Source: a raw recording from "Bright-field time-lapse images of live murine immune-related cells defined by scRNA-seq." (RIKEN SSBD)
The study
Single live mouse cells were filmed in bright field, then isolated by an automated cell picker and profiled by single-cell RNA sequencing, which gave each cell its type. One set covers three cell lines (T cell, leukemia, hematopoietic progenitor); the other covers primary peripheral blood mononuclear cells (CD4+ T, CD8+ T and B cells).

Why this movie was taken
It is one of many single-cell recordings, collected to pair live-cell images with a sequencing-based identity, and was not chosen for any event. It shows one primary CD8+ T cell. There is no fluorescent marker; grey levels are transmitted-light contrast and depend on focus. Nikon Ti2-E inverted microscope, 20x objective, one focal plane, 30 frames 1 min apart (0 to 29 min). The field is a 32 x 32 µm crop, enlarged 4x from 100 x 100 pixels (0.08 µm per pixel as shown), so fine detail is interpolated. The crop appears to be re-centred on the cell in each frame (inferred), so travel across the dish cannot be read. No treatment, stimulus or control is recorded; medium, temperature and substrate are unknown.

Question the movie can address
What do the outline, size, internal texture and optical contrast of this cell do over 29 min, if anything?

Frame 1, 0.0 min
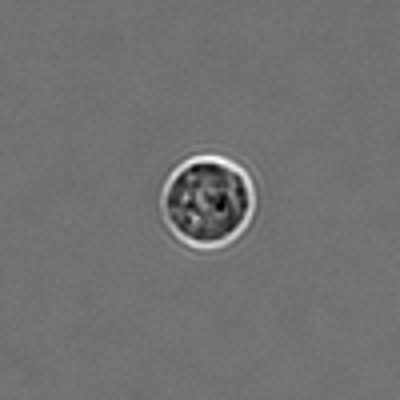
This is a single CD8+ T cell from mouse blood, the lineage that becomes cytotoxic after its receptor recognises peptide on MHC class I. Resting cells of this kind are known to be mostly nucleus, with compact chromatin and a thin shell of cytoplasm holding mitochondria and a few vesicles. A spectrin- and actin-rich cortex, linked to the membrane by ERM proteins, supports short microvilli and keeps the circulating cell round. Chemokine or antigen signals can loosen that cortex, so the cell polarises into a leading edge and a uropod within minutes. With no recorded stimulus, the movie asks whether this cell holds its shape, volume and internal order unaided, before its transcriptome is read.

The cell is now round and unpolarised, with no lamellipodium, uropod or bleb resolved. Its diameter of roughly 6.5 to 7.5 µm fits a small resting lymphocyte rather than an enlarged, activated blast. A sharp, continuous refractile rim suggests an intact membrane and a cell body denser than the medium, though focus also sets its brightness. The mottled interior probably combines chromatin clumps with overlying organelles; one focal plane cannot separate them. A slight flattening along one side of the outline may be a local cortical irregularity. Viability and activation state remain unproven.

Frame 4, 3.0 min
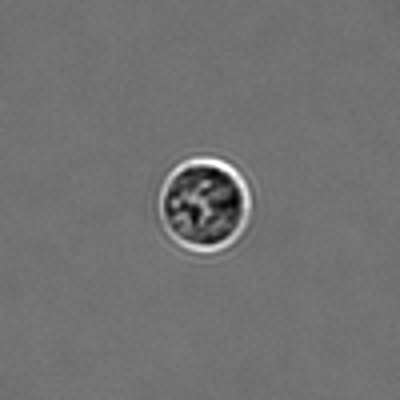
The CD8+ T cell keeps its round shape while its contents change, and in the last minute they turn largely as one body. Its diameter stays within about 0.2 µm and its rim stays continuous, with no protrusion, bleb or swelling, so shape and volume appear to be holding steady. The slight flattening of the outline is still there at 1 min but has smoothed out by 3 min, so it was either a shallow cortical irregularity that relaxed or one that turned out of view.

The mottling is largely redrawn over the first two minutes. From 2 to 3 min a branched pale region near the centre persists, and much of the pattern matches if it is turned about 25° in the image plane, so the cell or its nucleus probably spun. Chromatin in other cells moves slowly and locally (PMC4560783), so the nucleus is unlikely to have reorganised within the earlier minutes; tumbling out of the plane, nuclear turning, moving mitochondria and vesicles, or a small focus shift are better candidates. The cell also shifts by about 5 µm/min against the faint fixed pattern of the background. Rolling without slipping at that rate would turn it about 70° and lose the pattern seen from 2 to 3 min, so it did not simply roll then. Passive turning would not require a living cell, so viability remains unproven.

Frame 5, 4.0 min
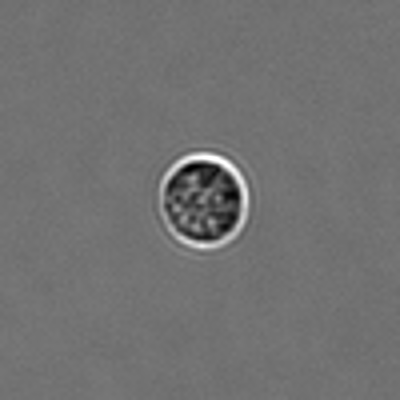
The CD8+ T cell keeps a quiet cortex around a shifting interior. The branched pale region that lasted from 2 to 3 min has broken into smaller pale and dark spots, and a dark wedge now lies beneath one part of the rim. In-plane spinning alone would carry the old pattern around intact, so it does not explain this. Rolling out of the plane could bring different organelles and chromatin into view, whereas mitochondria and vesicles moving over a nearly stationary nucleus could redraw only part of the pattern. A dark patch at one edge seems to keep its place, but it lies under the brighter side of the rim, where uneven illumination of a round cell would put it, so it does not favour local movement over a roll. The rim's contrast is similar, but a small focus shift could still contribute.

The outline looks very slightly more oval, by about 0.2 µm or less, so this is not evidence of polarisation. No protrusion, bleb or swelling appears; the cell still behaves like an unpolarised lymphocyte.

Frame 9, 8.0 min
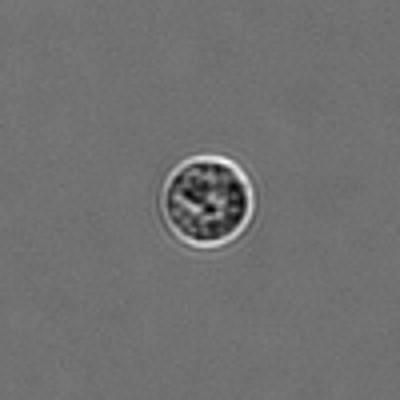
The CD8+ T cell still turns or moves its contents inside a steady, round cortex. Its diameter varies by less than 0.3 µm and ends near 7.3 µm, and the faint ovality at 4 min is gone. No protrusion or bleb forms, so nothing suggests polarisation or sustained volume change.

From 4 to 5 min much of the mottling is kept but rotated by about 40° in the image plane, in the same sense as the turn between 2 and 3 min, so the whole cell or its nucleus probably spun. After that no simple spin links the frames. A dark elongated spot beside a pale one appears near the centre at 6 min, another dark spot lies off-centre at 7 min, and by 8 min a pale bar separates two. If the first two are the same body, it moved about 1.5 µm in a minute, a speed that organelle transport, nuclear turning or tumbling could produce. Candidates include mitochondria, vesicles and the compact chromocentres known in mouse nuclei, but at this spacing in time none can be tracked. Slight defocus may also reverse their contrast.

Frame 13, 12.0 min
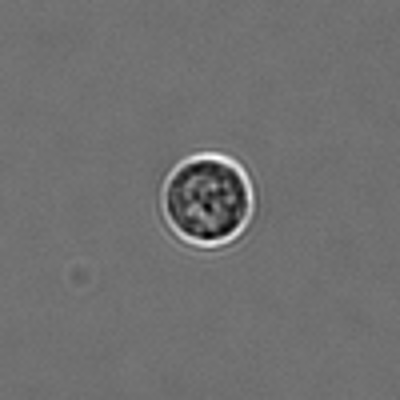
The CD8+ T cell's cortex shows its first brief irregularity, then returns to a round outline. At 10 min a knob protrudes 1 to 1.5 µm beyond the rim; it is absent at 9 and 11 min. Actomyosin pressure could have pushed out a small bleb, since blebs in other cells grow within tens of seconds (PMC9337749) and can retract quickly. A microvillar cluster turned into view, or debris touching the membrane, would look similar. A shallow corner at 11 min is smoothed by 12, with no lasting polarity or clear volume change.

A faint out-of-focus body passes the cell at 6 to 8 µm/min. It is already present alongside the knob at 10 min, so it is not a shed piece. It moves exactly with the fixed background pattern, so it is the cell that shifts relative to the imaging field. This is unlikely to be its own crawling: an elongated, crawling CD8+ T cell recorded from the same plate is displaced almost equally over its first 12 min, in a similar direction (67 and 69 µm). Drift of the plate, or a flow carrying both cells, fits better; only the flow would be expected to roll this one. The dark edge patch shifts partly around the rim, so cell contents as well as illumination may shape it.

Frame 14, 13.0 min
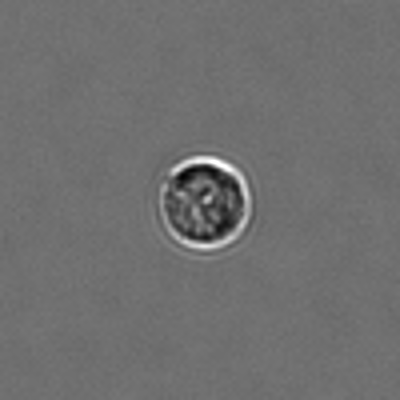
The CD8+ T cell shows a second brief irregularity at its edge, after the knob at 10 min. Its bright rim, continuous at 12 min, is now interrupted over about 1 µm, and dark material lies just inside the gap. A small bleb, membrane fold or microvillar cluster there could scatter light out of the rim, as could a shallow dent in the cortex or attached debris. A membrane rupture is less likely, because the cell stays near 7.3 µm across and its interior keeps its contrast. One frame cannot show whether the site is growing or retracting.

The contents are redrawn again: the dark spot near the centre at 12 min gives way to a paired pale and dark spot, and more dark material now lies under the rim near the gap. Rolling could change both the edge and the interior together, without any active cortical response. The out-of-focus body is gone, as its earlier speed would predict, so it no longer helps test that idea.

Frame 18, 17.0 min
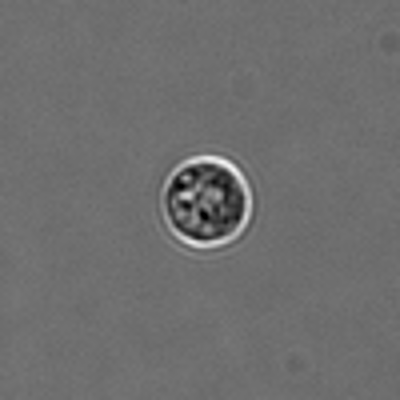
The CD8+ T cell lets a small part of its edge project again, then recovers a round outline within a minute. The gap seen at 13 min has closed by 14 min, so rupture now looks still less likely. A speck sits on the rim at a different site at 14 min; there, by 15 min, the outline rises to a blunt point about 0.7 µm high with a faint, interrupted rim. By 16 min it is gone. Three irregularities in six minutes could be repeated small blebs, pushed out by cortical tension and pulled back by actomyosin. One microvillar cluster or attached particle rolling through the focal plane would also explain them.

The body stays near 7.3 µm across, with no lasting polarity. Dark material under one side of the rim persists through 16 min, then largely fades as strong pale and dark spots appear opposite. The rim's uneven brightness persists, so illumination alone cannot explain that patch; rolling or organelle movement remains possible.

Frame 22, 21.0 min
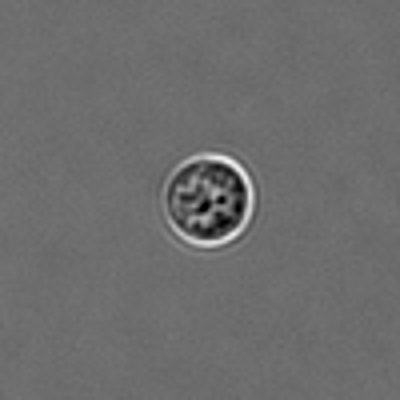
The CD8+ T cell stays round and unpolarised while being displaced passively. From 17 to 18 min, two faint bodies shift past it by nearly the same distance and direction, about 6 µm, and one continues at about 7.5 to 9.5 µm/min. Both move with the fixed background pattern, so the cell, not the bodies, shifts relative to the imaging field. T cells crawling this fast usually polarise, and this one does not; a polarised CD8+ T cell from the same plate is displaced in nearly the same direction by a similar total over the first 21 min. Equal displacement of a round cell and a crawling one points to drift of the plate or a shared flow rather than motility. Rolling without slipping would turn the cell 100° or more each minute, but plate drift would not roll it at all, so travel by itself does not show that rolling redraws the interior.

One side flattens at 18 to 19 min, with dark material beneath it, and is round again by 20 min. Persistence in one place for two frames fits a local cortical dent better than fast rolling. Internal contrast softens from 18 to 20 min, then strong dark spots return near the centre at 21 min. Turning, organelle movement or a focus shift could do this. Diameter holds near 7.3 µm.

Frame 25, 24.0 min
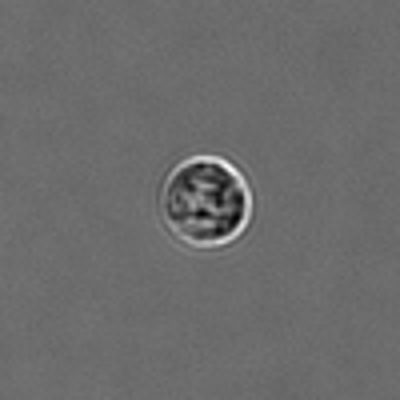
The CD8+ T cell holds one asymmetry while the rest of its interior keeps rearranging, which makes continuous fast rolling harder to accept. From 22 to 24 min, dark material stays under the brighter side of the rim, whereas the strong central spots of 21 min soften, break up, and give way to elongated pale and dark bands. The opposite side of the rim has meanwhile faded gradually, from nearly half the brightness of the bright side at the start to about a quarter now, as the cell drifts into a dimmer part of the field at 9 to 13 µm/min. Increasingly oblique illumination of a round cell would brighten one edge, dim the other and keep the crescent in place while the contents turn, so the crescent need not be a cell structure. Mitochondria and vesicles may also move, and slight focus changes could alter the internal contrast.

The cortex again varies only locally. Of two narrow breaks in the rim at 23 min, one lies in the faint side, where continuity is hard to judge; the other has closed by 24, when a small facet appears elsewhere, possibly a shallow dent or membrane fold. Diameter stays within about 0.3 µm of 7.3 µm, so there is no sign of sustained swelling, shrinkage or polarisation.

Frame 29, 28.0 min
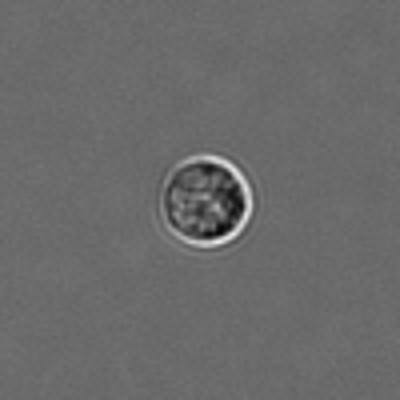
The CD8+ T cell again lets one spot on its cortex deform, then rounds up within a minute. At 25 min the outline tapers to a blunt corner, with a dark speck where the rim is interrupted, close to one of the breaks seen at 23 min and much like the point at 15 min; by 26 min the corner is gone. A small bleb or membrane fold pulled back by cortical tension would fit, as would a microvillar cluster or attached particle turning out of view. Its place on the faint side of the rim also makes an interruption easier to see there. Diameter stays within about 0.3 µm of 7.3 µm, without polarisation.

Inside, bands give way to fine grains at 25 min, a compact dark spot near the centre at 27, and softer mottling at 28. The dark crescent under the brighter rim nevertheless lasts from 22 to 28 min. Uneven illumination of a dense, round cell now seems its likelier main cause, so the crescent is weak evidence against rolling. Its earlier fading suggests that organelles or focus also contribute. No passing body is clear here, but the background pattern still slides past at about 9 to 12 µm/min, so the cell is still drifting relative to the field.

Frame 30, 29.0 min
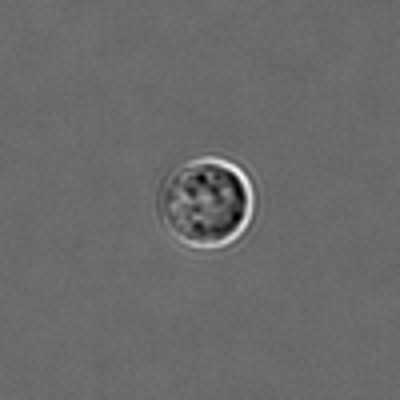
The CD8+ T cell ends the movie as it began in outline, a round, unpolarised lymphocyte about 7.3 µm across, with contents that still change within a minute. The soft mottling of 28 min gives way to several separate dark spots about 0.5 to 1 µm wide, which could be mitochondria, vesicles or chromocentres. Tumbling, organelle movement or a slight focus shift could bring them into contrast.

The rim is almost lost along the side opposite the dark crescent, over roughly a quarter of the outline. This is the end of a gradual fading rather than a sudden event: that side had nearly half the brightness of the other at the start and has about a tenth now. Membrane loss is unlikely, because the cell has not swollen and its interior stays contrasted. The fading accompanies a drift of about 230 µm, almost in a straight line, across a field that grows dimmer, so a changing illumination angle fits best, and the crescent is probably mainly optical too.

Over 29 min, the cell shows no volume change large enough to resolve and recovers from each small edge irregularity, which fits an undisturbed resting cortex. Its drift is matched by a crawling cell on the same plate and so is not motility. Tumbling could explain much of the interior change, and neither active blebbing nor viability is proven.

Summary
This CD8+ T cell appears to behave as an unpolarised, resting-type lymphocyte: a round cortex encloses contents that rearrange. In other leukocytes, membrane-linked ERM proteins maintain cortical tension and symmetry until chemoattractants trigger their brief dephosphorylation and polarity begins (PMC7073024). Here the cell stays about 7.3 µm across from 0 to 29 min, without a lasting leading edge or uropod. Two other CD8+ T cells of the same dataset, one from the same plate, elongate and protrude within minutes, so this cell's quietness is not shared by all its kind under these conditions.

Its edge is disturbed only briefly: a knob at 10 min, a rim gap at 13, blunt points at 15 and 25, and flattening at 18 to 19. Each resolves within one or two frames. Small blebs pulled back by the cortex would fit, as would microvilli or attached particles turning through focus.

The interior is redrawn almost every minute, except that much of the pattern turns as a unit by about 25° from 2 to 3 min and 40° from 4 to 5 min. The cell also drifts about 230 µm, nearly straight, at 5 µm/min early and about 9 to 12 µm/min late. The polarised cell from the same plate shows the same net drift, so plate drift or a shared flow is likelier than motility. The rim fades progressively along one side, probably for optical reasons.

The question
The movie answers partly. Outline and size are clearest: the cell remains round, with brief local irregularities, and its diameter varies by about 0.3 µm, as 0, 8, 13, 24 and 29 min show. An error of that size corresponds to about 14% of the volume of a sphere, so smaller volume changes could be missed. Texture clearly changes between those frames, but its cause is unresolved. Contrast changes too: the rim is already uneven at 0 min, its faint side having nearly half the brightness of its bright side; this falls to about a third at 8 min and a tenth at 29, with a local gap at 13. The fading accompanies drift into a dimmer part of the field, so illumination is its likeliest cause. Activation state and viability are not answered.

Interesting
1. Repeated edge irregularities (10, 13, 15, 25 min) could be small blebs testing cortical attachment. Confidence that the edge changes is fairly high; that it blebs is low. Imaging every second with membrane and F-actin labels would separate blebs from particles, and myosin inhibition should reduce true blebbing.

2. The contents change within a minute under a stable outline. This could be whole-cell tumbling, nuclear turning or organelle transport. I am confident in the change, and fairly confident that the cell or nucleus spun from 2 to 3 and 4 to 5 min; I do not favour rolling driven by travel, because rolling without slipping should have lost the pattern in those minutes, and a B cell on another plate that hardly drifts also redraws much of its interior between many frames. Nuclear and mitochondrial dyes, surface-bound beads and fast z-stacks would distinguish these; fixed cells on the same plate would show what passive motion can do.

3. A dark crescent tends to lie under the brighter rim from the start and is steady from 22 to 29 min, while the opposite rim fades. This is probably optical, though a nucleus displaced to one side, and so early polarity, is possible; confidence in polarity is very low. Nuclear and centrosome labels, with beads placed along the same path as optical controls, would test it.

